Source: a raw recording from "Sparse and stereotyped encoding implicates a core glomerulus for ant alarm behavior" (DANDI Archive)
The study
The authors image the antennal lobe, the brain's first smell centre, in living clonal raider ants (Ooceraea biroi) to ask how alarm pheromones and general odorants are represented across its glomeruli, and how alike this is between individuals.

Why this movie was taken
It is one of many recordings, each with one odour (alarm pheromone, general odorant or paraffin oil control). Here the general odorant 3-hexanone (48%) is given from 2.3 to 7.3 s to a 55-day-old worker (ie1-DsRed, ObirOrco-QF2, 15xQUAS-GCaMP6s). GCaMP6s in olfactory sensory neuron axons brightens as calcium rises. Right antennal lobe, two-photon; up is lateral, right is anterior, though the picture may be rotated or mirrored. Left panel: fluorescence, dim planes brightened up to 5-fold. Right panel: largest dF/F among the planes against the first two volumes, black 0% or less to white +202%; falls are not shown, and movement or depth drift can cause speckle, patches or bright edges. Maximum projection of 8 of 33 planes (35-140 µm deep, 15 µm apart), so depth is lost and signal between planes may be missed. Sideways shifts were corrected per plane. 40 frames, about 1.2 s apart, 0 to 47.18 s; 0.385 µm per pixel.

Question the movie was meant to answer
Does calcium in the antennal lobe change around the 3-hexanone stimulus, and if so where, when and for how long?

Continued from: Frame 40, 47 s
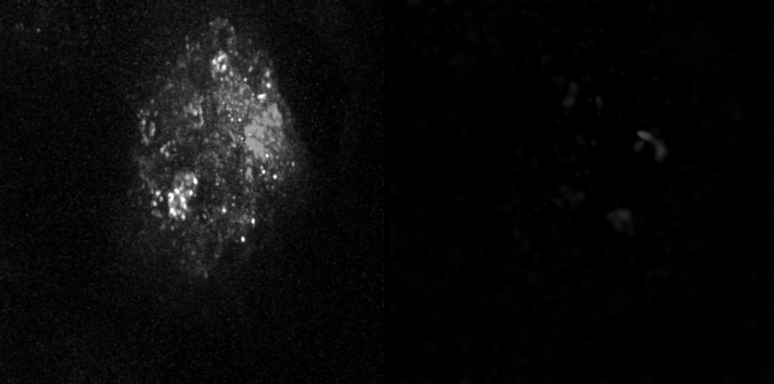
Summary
Olfactory sensory axons carry odour signals from the antenna into the antennal lobe, where each glomerulus probably pools neurons sharing a receptor. GCaMP6s reports calcium in these axons, the lobe's input. At 0–2 s they were quiet relative to baseline. From about 4 s, with 3-hexanone flowing, a curved patch lying over the dense axon region brightened, followed by lateral, central and weak medial patches. The patches strengthened to about 8 s, past valve closure at 7.3 s. By 11 s the lateral and central glomeruli were already some 15–20% weaker, while the curved patch and its nestled partner crested at about 12–13 s. Calcium then cleared unevenly, and the curved and anterior medial patches remained clearest at 47 s. The brain probably shifted at 10, 24 and 42–44 s, displacing resting axons and producing false bursts of signal, then returned each time to show the same fading map. Unresponsive axons dimmed by about a quarter, probably through bleaching, so late dF/F understates remaining calcium. Lingering ketone, slow receptor shut-off and slow calcium removal could all sustain the tail.

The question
Largely answered for these planes. Calcium rises after 3-hexanone onset in a limited set of glomeruli: curved, lateral and central patches strongly (by roughly 120–160% at their peaks), medial ones weakly (4–8 s frames). The response is strongest around 8–12 s, although the 10 s volume is unreliable. General decay is visible from about 13 s, and 41 and 47 s show two inputs outlasting the others. The tail lasts at least 40 s after valve closure, so its end is unknown. A second 3-hexanone recording of this ant shows much the same map, order and long tail, and its ethanol recording does not show the lateral, central and curved map, so airflow or diluent alone is unlikely. The paraffin oil control was not examined; ethanol did light a ring near the round glomerulus, so that one's selectivity is less certain. The 10, 24 and 42–44 s volumes cannot be used. Onset is known only to about one volume, only 8 of 33 planes are shown, falls are hidden and bleaching is uncorrected.

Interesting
1. Persistence does not follow response strength. At 41 s the weak anterior medial patch keeps over a third of its peak, as the curved patch does, while the strong lateral and central glomeruli keep under a tenth. This suggests receptor-specific adaptation or axon-specific calcium removal. Only moderately sure: the map survives three shifts, but in the second 3-hexanone recording the anterior medial patch persists little better than the lateral one. Test with more repeats, shorter and weaker pulses, an odour sensor at the antenna, and single-sensillum recordings.

2. The curved patch responds first and decays last, which would fit a receptor highly sensitive to 3-hexanone. The same place leads and lasts in this ant's second 3-hexanone recording, so the timing is fairly secure, but its cause is not: planes are scanned at different moments, and slow adaptation could prolong the signal. Test with a dilution series and faster imaging; a sensitive input should respond at the lowest dose.

3. The brain appears to move repeatedly along a similar path, roughly 15 and 18 s apart, and spring back. Fairly sure of displacement, because resting anatomy rearranges in a similar way and returns. Four other recordings, two from this ant, show no such repeated jumps, so the movement is not a fixed consequence of odour delivery; a head or gut muscle cause is a guess. Test by tracking DsRed if it labels the brain, and by filming the mouthparts and abdomen.

